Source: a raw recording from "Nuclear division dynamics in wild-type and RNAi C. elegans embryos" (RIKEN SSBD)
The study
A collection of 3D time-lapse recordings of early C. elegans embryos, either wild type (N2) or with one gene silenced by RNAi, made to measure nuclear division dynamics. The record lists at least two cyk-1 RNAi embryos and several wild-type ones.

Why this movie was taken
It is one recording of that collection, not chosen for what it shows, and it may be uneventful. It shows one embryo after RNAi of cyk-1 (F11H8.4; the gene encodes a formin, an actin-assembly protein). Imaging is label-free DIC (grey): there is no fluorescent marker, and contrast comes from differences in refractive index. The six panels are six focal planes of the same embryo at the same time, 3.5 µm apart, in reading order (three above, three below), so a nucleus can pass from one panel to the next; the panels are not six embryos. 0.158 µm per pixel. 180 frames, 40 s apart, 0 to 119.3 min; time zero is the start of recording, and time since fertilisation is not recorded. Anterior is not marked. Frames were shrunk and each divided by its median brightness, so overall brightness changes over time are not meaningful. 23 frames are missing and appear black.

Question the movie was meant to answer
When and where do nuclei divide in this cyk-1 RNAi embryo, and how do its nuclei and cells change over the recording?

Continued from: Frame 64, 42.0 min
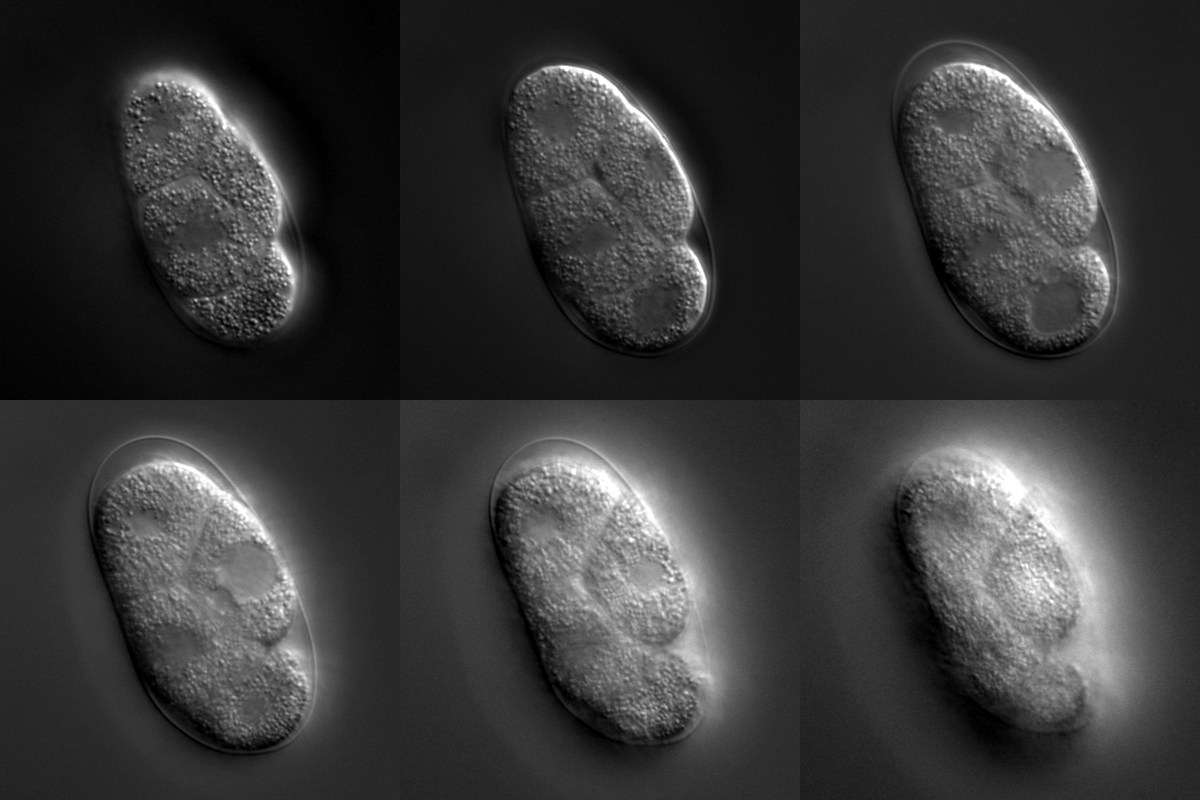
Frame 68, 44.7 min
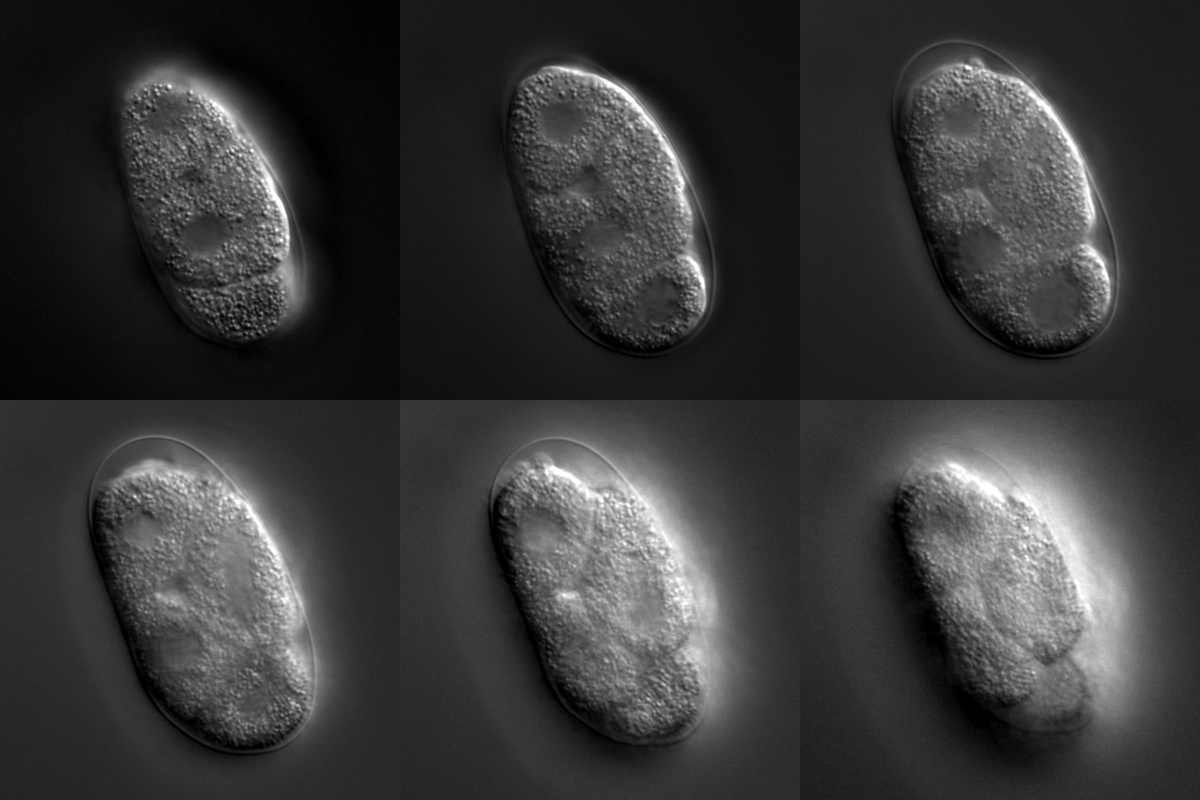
EMS now joins ABa and ABp in mitosis, while P2 still lags. EMS's large round clearing loses its edge from 42.7 min and becomes a paler streak along the embryo's long axis by 44.7 min, consistent with envelope breakdown followed by spindle formation or elongation. In wild type, P2's Wnt and Src signals help rotate the EMS spindle onto this axis.

ABa now has broad clearings at shallow and deep levels, with a narrower one between. This suggests a spindle with separating poles near the viewing axis, probably late anaphase, since centrosomal asters also exclude granules. ABp shows laterally offset shallow and deep clearings, perhaps two spindle poles, so the AB daughters remain nearly synchronous.

The ABp–P2 boundary sharpens in the shallowest plane, where their notch closes, so that contact persists. A small gap remains among ABa, ABp and EMS. Their shallow boundaries are faint, but ABa–EMS is still visible deeper. No new furrow is clear; the small protrusions at the anterior surface could be mitotic blebs or, less likely, a polar body.

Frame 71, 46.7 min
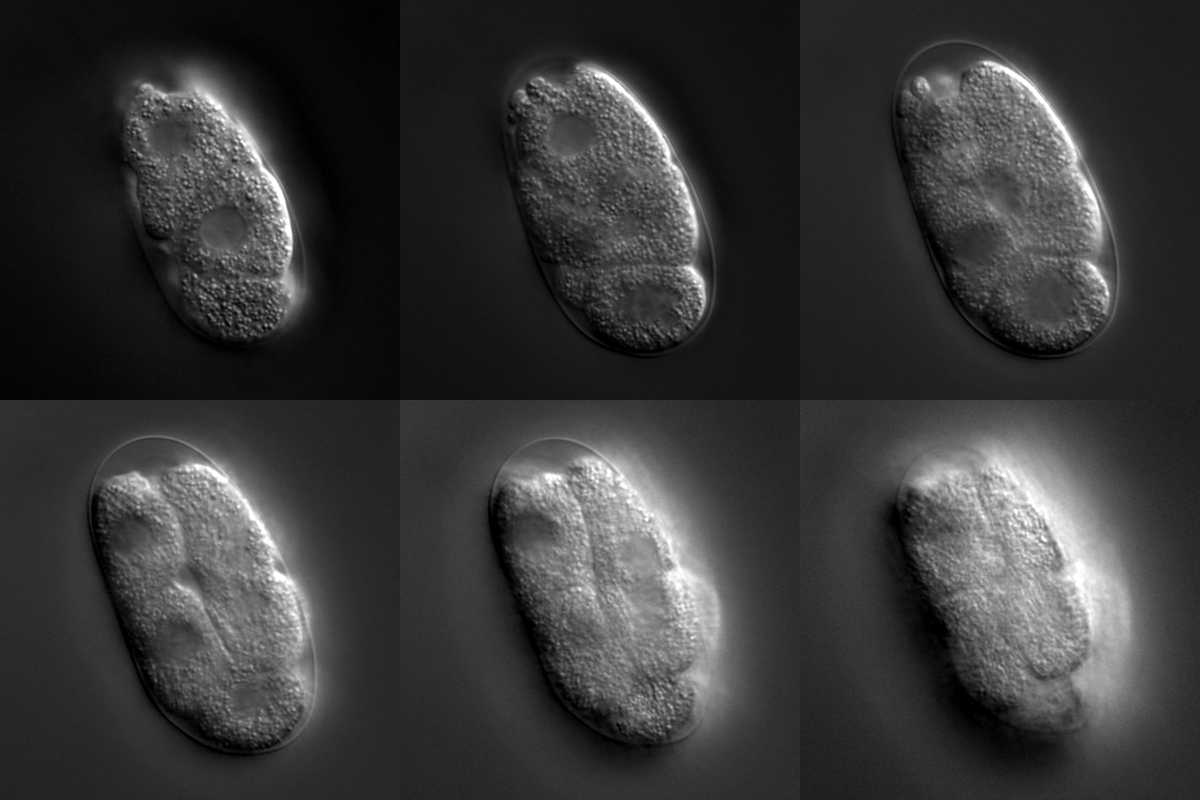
ABa and ABp have now separated their chromosome sets and are rebuilding two nuclei each. Their paired clearings, one shallow and one deep, sharpen into discs over about two minutes, most crisply in the shallowest plane, while the plane between ABa's pair loses its clearing. This fits late anaphase passing into telophase along the viewing axis. A surface notch deepens between the two shallow daughters, and a long internal boundary sharpens, so cells are rounding apart. Separating membranes parallel to the focal planes would be hard to see, so I cannot confirm cytokinesis. The anterior blebs fit raised cortical contractility.

EMS is still elongated along the embryo's long axis, with diffuse clearings and no furrow across it. In wild type, ABa and ABp divide together and EMS follows along this axis, so order and orientation both look normal. P2 keeps its large nucleus, now more ragged in outline, perhaps approaching envelope breakdown.

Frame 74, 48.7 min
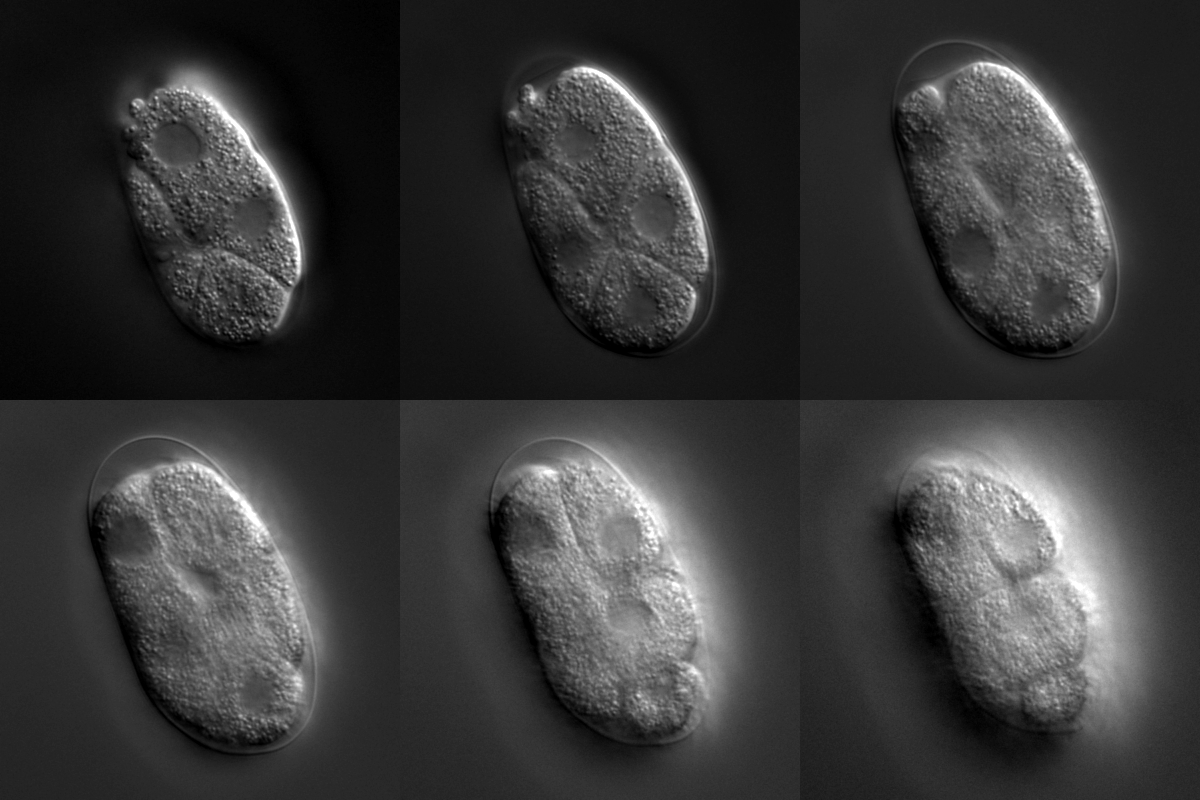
The embryo reaches about seven cells as EMS divides along the long axis, roughly two minutes after the AB pair, and P2 begins to separate its chromosomes. A furrow bites into EMS from its outer surface at 47.3 min and crosses the deepest plane almost at once. By 48.7 min a round nucleus has sharpened on either side of it. This timing and axis fit EMS making MS anteriorly and E next to P2; in wild type, Wnt and Src signals from P2 orient this spindle.

The four AB granddaughter nuclei also round up. An oblique boundary now separates the posterior pair, ABp's daughters, so that cytokinesis looks successful. Membranes within the anterior pair are harder to see.

P2 rounds up and its boundary becomes curved. Its nucleus is still a broad disc at 47.3 min, but by 48.7 min there are separate shallow and deep clearings, and a small cell bulges at the deep posterior surface. This suggests anaphase and early cytokinesis along the viewing axis. EMS and P2 can divide with little CYK-1 function, whereas ABa and ABp are sensitive to its loss (PMC6054530), so ABp's cleavage is the stronger sign that CYK-1 loss is partial.

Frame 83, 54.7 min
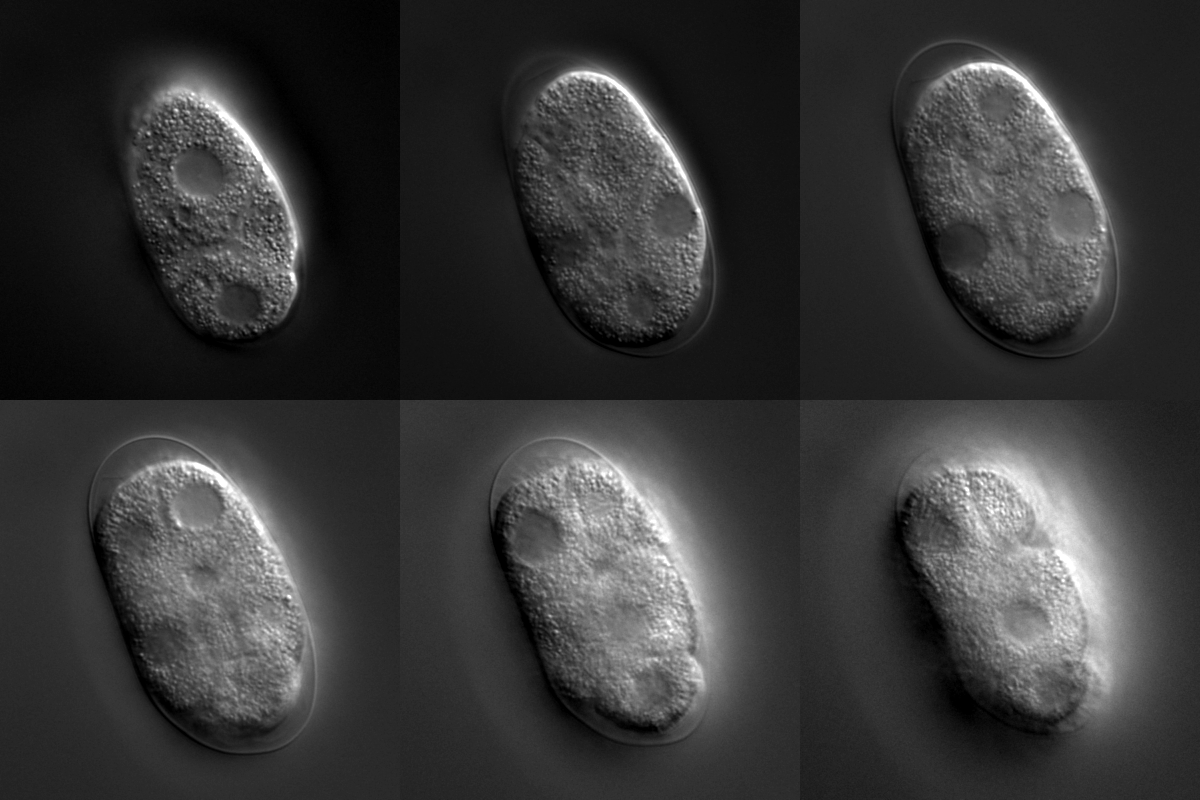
P2 completes its nuclear division, bringing the embryo to eight nuclei. By 50.7 min its separated clearings have become two round nuclei, one shallow and one deep, with the deep one in a small, bulging posterior cell. This fits germline P3 beside E's ventral side and a larger C dorsally, as in wild type, although their separating membrane lies nearly parallel to the focal planes and cannot be confirmed.

All eight nuclei then enlarge in interphase. MS's nucleus moves inward, from the two deepest planes to the middle ones, while E's moves deeper, so neighbouring cells or their nuclei are repositioning. The anterior blebs retract by about 52 min and cell outlines flatten, probably because cortical contractility falls after mitosis; this favours blebs over a polar body. Shallow boundaries fade, but no two nuclei come together in one cell, so I see no clear cytokinesis failure.

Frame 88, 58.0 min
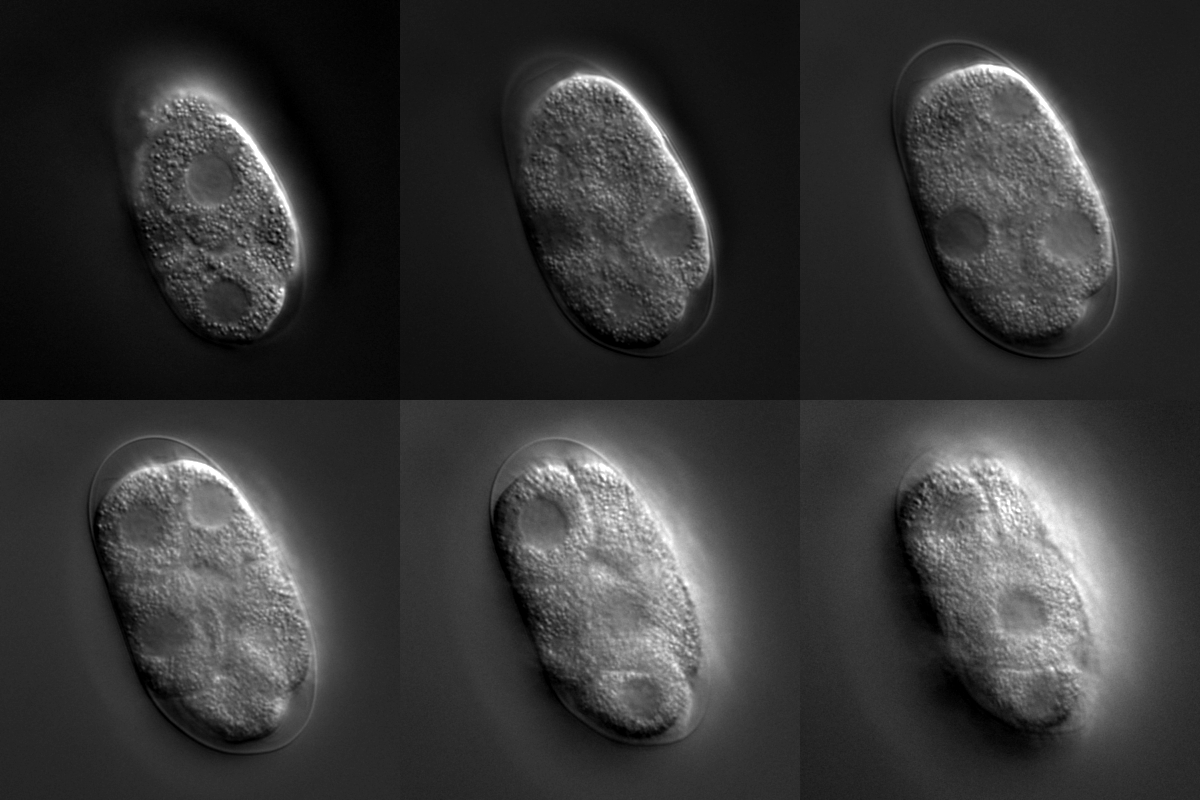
The embryo stays at eight nuclei in interphase while its cells spread against one another, so this interval is contact remodelling rather than division. All eight nuclei remain distinct and round, with no convincing envelope breakdown.

The deep anterior cells flatten together. The open surface notch behind one of them has largely filled by 56.7 min, while a long boundary between the two sharpens. The nucleus tentatively identified as MS becomes visible nearer mid-depth, level with its anterior neighbour, continuing its shift inward. At the posterior pole, the P3-like cell loses its one-sided bulge and spreads across the end of the embryo, with a nearly transverse membrane now separating it from E. Low interphase cortical tension and cadherin adhesion probably enlarge these contacts, though tilting of cells could also bring membranes into view.

The sharp boundaries, each with separate nuclei on either side, show that these cleavages have held, further favouring partial CYK-1 loss. Small protrusions reappear at the shallow anterior surface from 56.7 min, possibly renewed blebbing.

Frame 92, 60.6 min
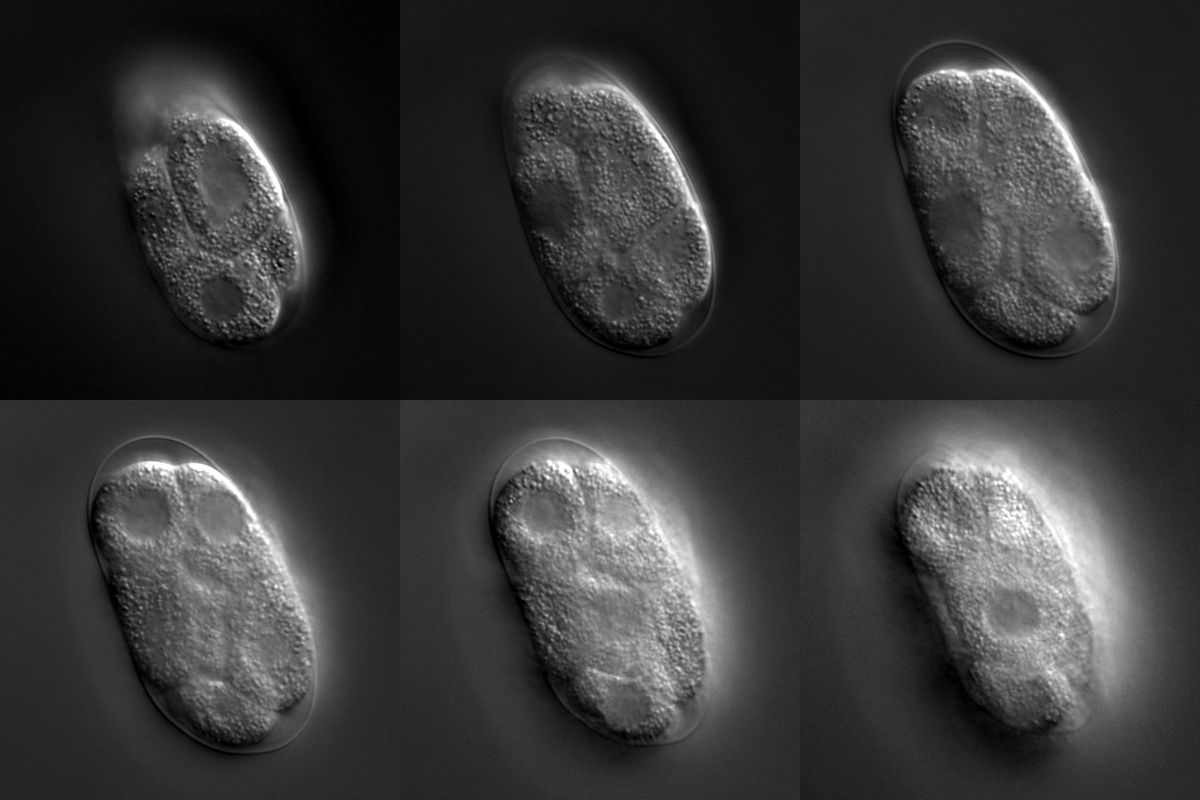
Several AB granddaughters appear to be starting their next mitosis, while the other lineages stay in interphase. Through 60.0 min the shallow anterior nucleus is still a round disc. By 60.6 min its clearing is angular and drawn out along the embryo's long axis, as expected when centrosomal asters distort the nucleus and its envelope breaks down. The two laterally opposed mid-embryo nuclei also blur at 60.6 min, consistent with near-synchronous AB entry. No paired clearings show anaphase yet.

The inferred C nucleus at the posterior shallow surface and the deep E nucleus remain sharply round, and P3 shows no clear mitotic change. The anterior pair below also keep distinct nuclei; one should be MS and the other the fourth AB cell, which may lag slightly.

From 59.3 min clefts deepen between cells, outlining the shallow anterior cell and notching the anterior surface, probably because mitotic cortical tension rounds AB cells away from their neighbours. These reopening boundaries strengthen the case that earlier cleavages held.

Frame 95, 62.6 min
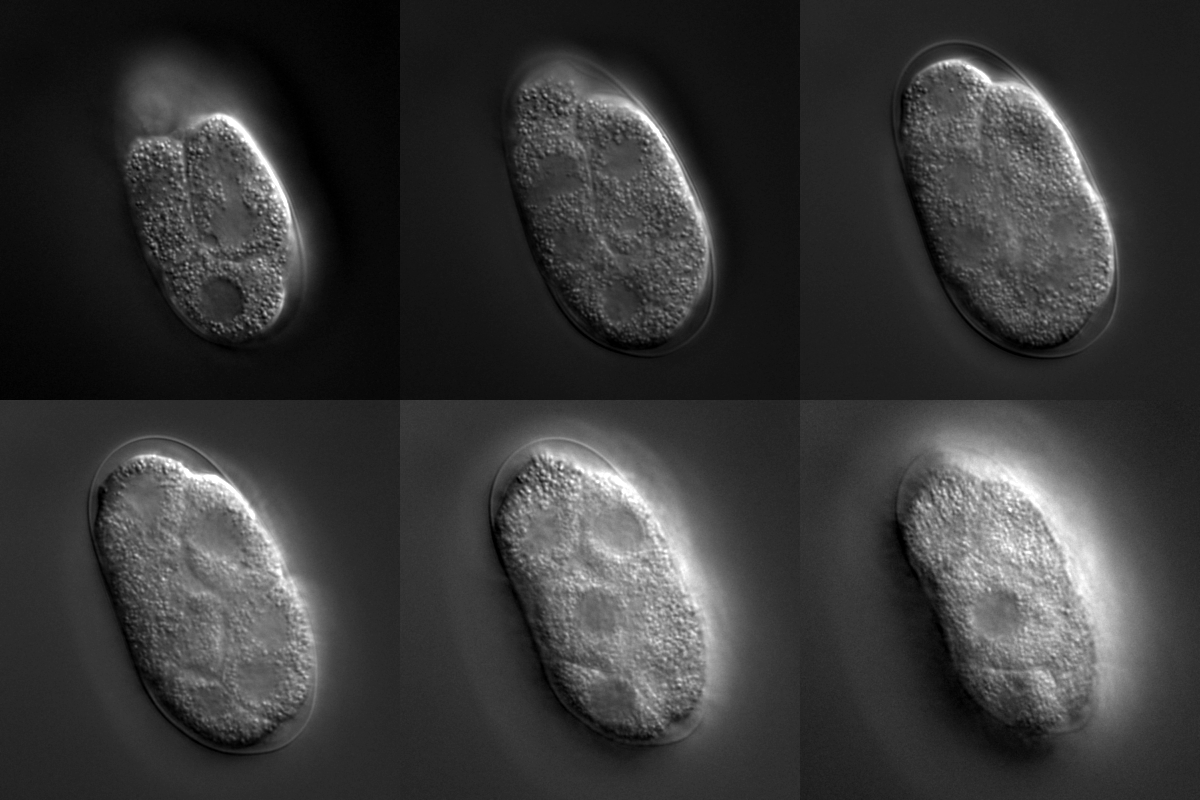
The AB cells press on through mitosis, and some are probably beginning anaphase. Between 61.3 and 62.6 min the clearing in the shallow anterior AB cell stretches along the embryo's long axis as granules invade it. Just below, it appears as two separated clearings, consistent with spindle poles moving apart. The AB cell beside it also shows paired clearings, but its opposite counterpart remains too diffuse to stage.

One nucleus of the deep anterior pair dissolves into a blurred clearing while its neighbour stays smooth and round. The first is therefore probably the fourth AB cell, slightly late, and the second MS. E, C and P3 also keep interphase nuclei, preserving the lineage-specific timing. E's nucleus becomes visible one plane shallower.

The fourth AB cell pushes into the anterior eggshell space, while MS's nucleus shifts posteriorly and the notch between them becomes skewed. Mitotic shape change within the shell probably drives this. No furrow clearly crosses any AB cell, so their cytokinesis remains untested this round.

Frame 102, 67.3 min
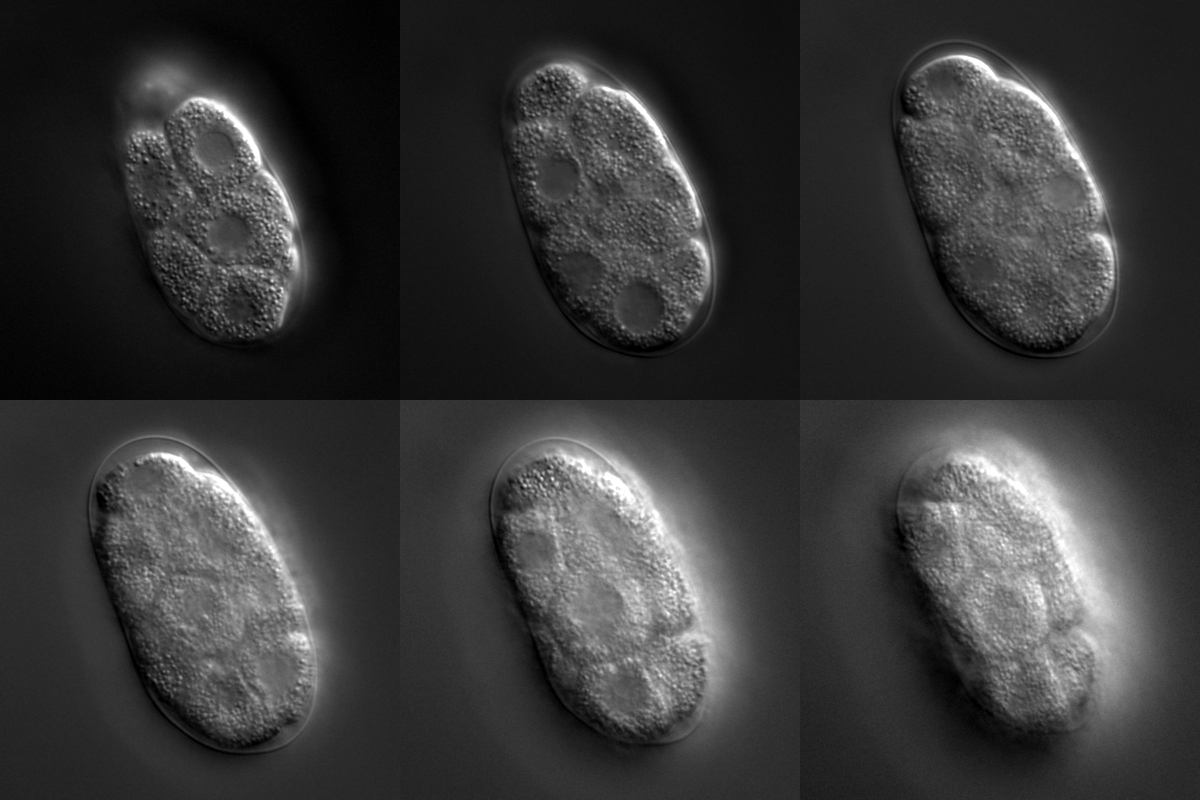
All four AB cells finish nuclear division, taking the embryo to about twelve nuclei: eight AB descendants plus MS, E, C and P3. By 65.3 min the shallow AB cell has two nuclei along the long axis, and its flanking counterparts resolve into pairs by 67.3 min. The late fourth AB cell has also divided: a boundary appears behind its anterior cap at 64.0 min and persists, with one nucleus in the cap and another deeper. Clefts separating the shallow pair and notching the posterior flank suggest that most cytokineses are succeeding, though membranes are not visible between every pair.

MS probably enters mitosis next. Its nucleus is still round at 66.0 min but becomes a broad, blurred clearing by 67.3 min, as in envelope breakdown. E's nuclear edge also softens, perhaps prophase. This matches wild-type order, in which MS and E follow AB.

C and P3 keep round nuclei. C's nucleus shifts one plane deeper, probably displaced by the AB daughters crowding above it.

